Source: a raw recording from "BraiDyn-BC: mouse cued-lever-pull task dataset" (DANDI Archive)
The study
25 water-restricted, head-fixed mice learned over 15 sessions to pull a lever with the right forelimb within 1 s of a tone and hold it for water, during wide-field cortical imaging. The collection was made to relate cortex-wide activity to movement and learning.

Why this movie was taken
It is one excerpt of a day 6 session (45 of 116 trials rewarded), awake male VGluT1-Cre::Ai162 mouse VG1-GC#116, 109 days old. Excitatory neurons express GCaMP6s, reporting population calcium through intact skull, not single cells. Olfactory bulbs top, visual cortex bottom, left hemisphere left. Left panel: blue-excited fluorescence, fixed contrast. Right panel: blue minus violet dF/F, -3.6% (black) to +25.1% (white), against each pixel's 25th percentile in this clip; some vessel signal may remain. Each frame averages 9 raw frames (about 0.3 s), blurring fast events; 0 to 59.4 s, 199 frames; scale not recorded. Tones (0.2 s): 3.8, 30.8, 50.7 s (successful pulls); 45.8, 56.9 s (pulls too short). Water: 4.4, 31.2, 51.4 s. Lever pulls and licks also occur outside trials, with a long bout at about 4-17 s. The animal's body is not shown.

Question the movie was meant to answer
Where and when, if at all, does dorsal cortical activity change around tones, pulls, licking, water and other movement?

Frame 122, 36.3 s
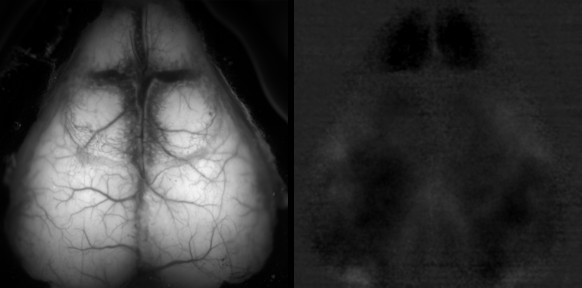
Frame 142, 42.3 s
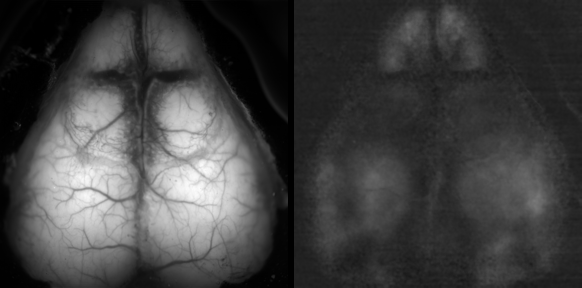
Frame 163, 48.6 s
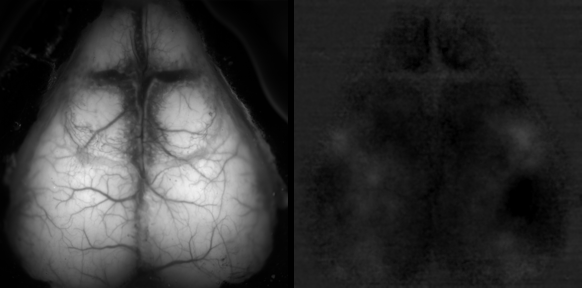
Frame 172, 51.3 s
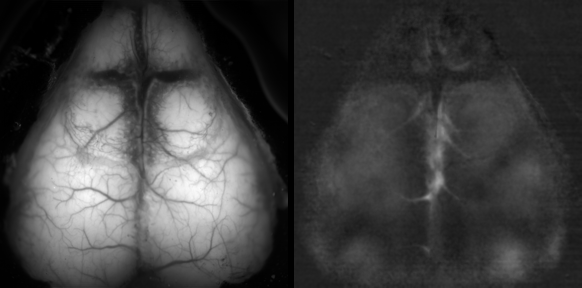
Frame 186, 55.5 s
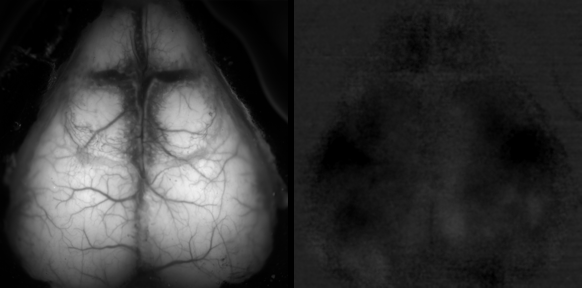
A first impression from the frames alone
The bulbs repeatedly sink far below baseline in still periods before movement, and four of five tones arrive with them low. Both bulbs go black at 36.3-37.2, 45.6, 50.7 and 55.8 s, much deeper than most cortex, and remain dark at 57.3-57.6 s although the sinus flare and cortical rise have begun. They recover within about a second or more of movement resuming. They were also dark at 1.2-1.5 s, without a tone nearby. The bulbs are only faint at the second tone, and near or above baseline at the first. Inference: slow breathing or a sniffing pause during stillness could lower the bulb output, and if tones are delivered only after the lever has been still, tones would preferentially sample this state. A bulb-specific blood change is an alternative. The background does not predict it.

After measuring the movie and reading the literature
Smell centre quiets when the mouse stops acting
In awake mice doing a lever task, calcium signal in the olfactory bulbs fell during all 43 pauses of at least 2 s in pulling and licking (below baseline on average in 25), and because the task sounds its cue only after the lever has been left alone, cues often arrive in this low state.

The cause is untested: breathing was not recorded in this material and no calcium-insensitive mouse was available.

What is seen is firm. The olfactory bulbs sink below baseline seven times in this clip, to -5.5% in the blue panel, which is neither clipped nor saturated there. The corrected panel hides the depth because black is its limit of -3.6%. In four of six sampled frames no cortical tile was as low as the bulbs. Image motion was negligible. Reconstructed violet barely moved at 36.3 s and is about a third or less of the deepest dips, but about half of the shallow dip at 48.6 s.

The title is too strong. Three of five tones, not four, found the bulbs below baseline, and at 57.3-57.6 s they are not fully dark. Nor is every quiet period low.

The pattern repeats. In five awake movies from four mice, bulb signal fell in 43 of 43 pauses of at least 2 s in pulling and licking, 26 of them without a tone; it averaged below baseline in 25. Low rank in pauses held in 5 of 5 movies, in 4 of 5 after removing simultaneous cortical signal, but in only 3 of 5 after removing cortex at lags up to 1.8 s. Away from tones it held in 3 of 5, not in the main movie, where just 10 frames remained. Violet was also lower in pauses in 3 of 5, yet bulb blue stayed low in 4 of 5 with cortex and violet removed. In rec_16131006 blood signal cannot be excluded. The anaesthetised bulb is nearly flat, a weak control.

Tones sample this state: 10 of 18 fell in the lowest quarter of bulb signal, and 6 of 13 when the tone around which each clip was cut is dropped (mean rank 0.25, p<0.001). No anticipation is needed: the Methods extend the interval whenever the lever is pulled.

Excerpting and the 25th-percentile baseline fix where zero lies, not the ranks; 0.3 s averaging cannot make dips lasting 1-2 s but hides single breaths.

Loss of active sniffing is the likeliest cause, about 60%, by inference. Whole-bulb fluorescence in awake mice rises with sniff bursts even in clean air (PMC3610170), the nearest known result. Arousal or feedback is a live rival: the source notes that bulb traces match pupil dilation. What is left as new is the trough in action pauses of a non-olfactory task and its overlap with cues, not found in the text searched; Fig. 7 could not be viewed. It is a new case of a known kind, and a practical caution for cue-aligned analysis.

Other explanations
1. Bulb-specific blood or oxygen change. For: locomotion and respiration change oxygenation in cortex and bulb (PMC6893036); violet is lower in pauses in 3 of 5 movies and about half of the 48.6 s dip. Against: in four movies violet SD is 0.75-1.2% vs blue 3.3-5.0%, and the effect survives removing violet and cortex in 4 of 5. In rec_16131006 violet tracks the bulb (r=0.97), perhaps because dim pixels are damped there: untestable. About 8% as main cause.
2. Global arousal, neuromodulation or cortico-bulbar feedback without a sniffing change. For: the source says bulb traces closely match pupil dilation; lagged cortex removes the effect in 2 of 5 movies; VGluT1 axons from feedback areas may contribute (established knowledge). Against: four sampled dips are bulb-only. About 25%; not exclusive of sniffing.
3. Anticipation or breath-holding for the tone. Against: the 36.3 s dip has no tone, and 26 of 26 no-tone pauses also fall. For: away from tones the main movie is not significant (10 frames), and matched comparisons are small (0-7 frames per still-period tone). About 5%.
4. Motion, display, averaging or excerpt artefact. A 25th-percentile baseline guarantees some negative frames, black is a clip limit, and clips were cut around a tone. Against: ranks do not depend on baseline; dips are in the blue panel and confined to bulbs; the tone result survives dropping the first tone. Averaging to 0.3 s cannot create 1-2 s dips, though it hides single breaths. About 2%.

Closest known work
Nearest: PMC3610170 (opened): wide-field GCaMP2 of mitral/tufted cells in awake head-restrained mice; whole-bulb fluorescence rises with sniff bursts even in clean air, tied to respiration and not hemodynamics. Same: whole-bulb, odour-independent fluctuation. Differs: sniffing measured, no lever task, no cortex. Left as new: the trough in action pauses of a non-olfactory task, its lag behind cortex, and its overlap with cues.
PMC6306510 (opened): inhalation duration changes baseline mitral/tufted activity without odour; cites earlier work that rapid sniffing bouts do so. Differs: single-cell electrophysiology.
PMC6030445 (keyword passages): spontaneous fast sniff bouts between trials change membrane potential without odour. Differs: odour task.
PMC7378796 (keyword passages): baseline sniff-locking of OSNs and output neurons. Differs: cycle scale.
PMC12307678 (source): OB trace matches pupil in one session.
PMC9671502 (keyword passages): mice reduce movement before self-initiated lever pulls with a 3 s lockout; 'olfactory' was found only for alignment landmarks.
PMC6893036 (keyword passages): oxygenation rises in cortex and bulb with locomotion and respiration; the hemodynamic rival.

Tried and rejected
Could not be run: airflow or face-video respiration, calcium-insensitive control, whole-session averages. Bulb motion rejected (SD 0.03 px). Violet equally large: rejected overall, but violet is lower in pauses in 3 of 5 movies and about half of the 48.6 s dip. Tone-specific lowering: not shown; matched samples too small. Lagged cortex regression weakens the bulb-specific claim (3 of 5). Away from tones, main movie not significant (n=10). Load sensor in 2 s bins: r 0.24-0.65; shift test floor p=0.036. Anaesthesia differs in day and drug as well as movement, so is a weak control. 'Still' means no pull or lick; other body movement was not timed finely.

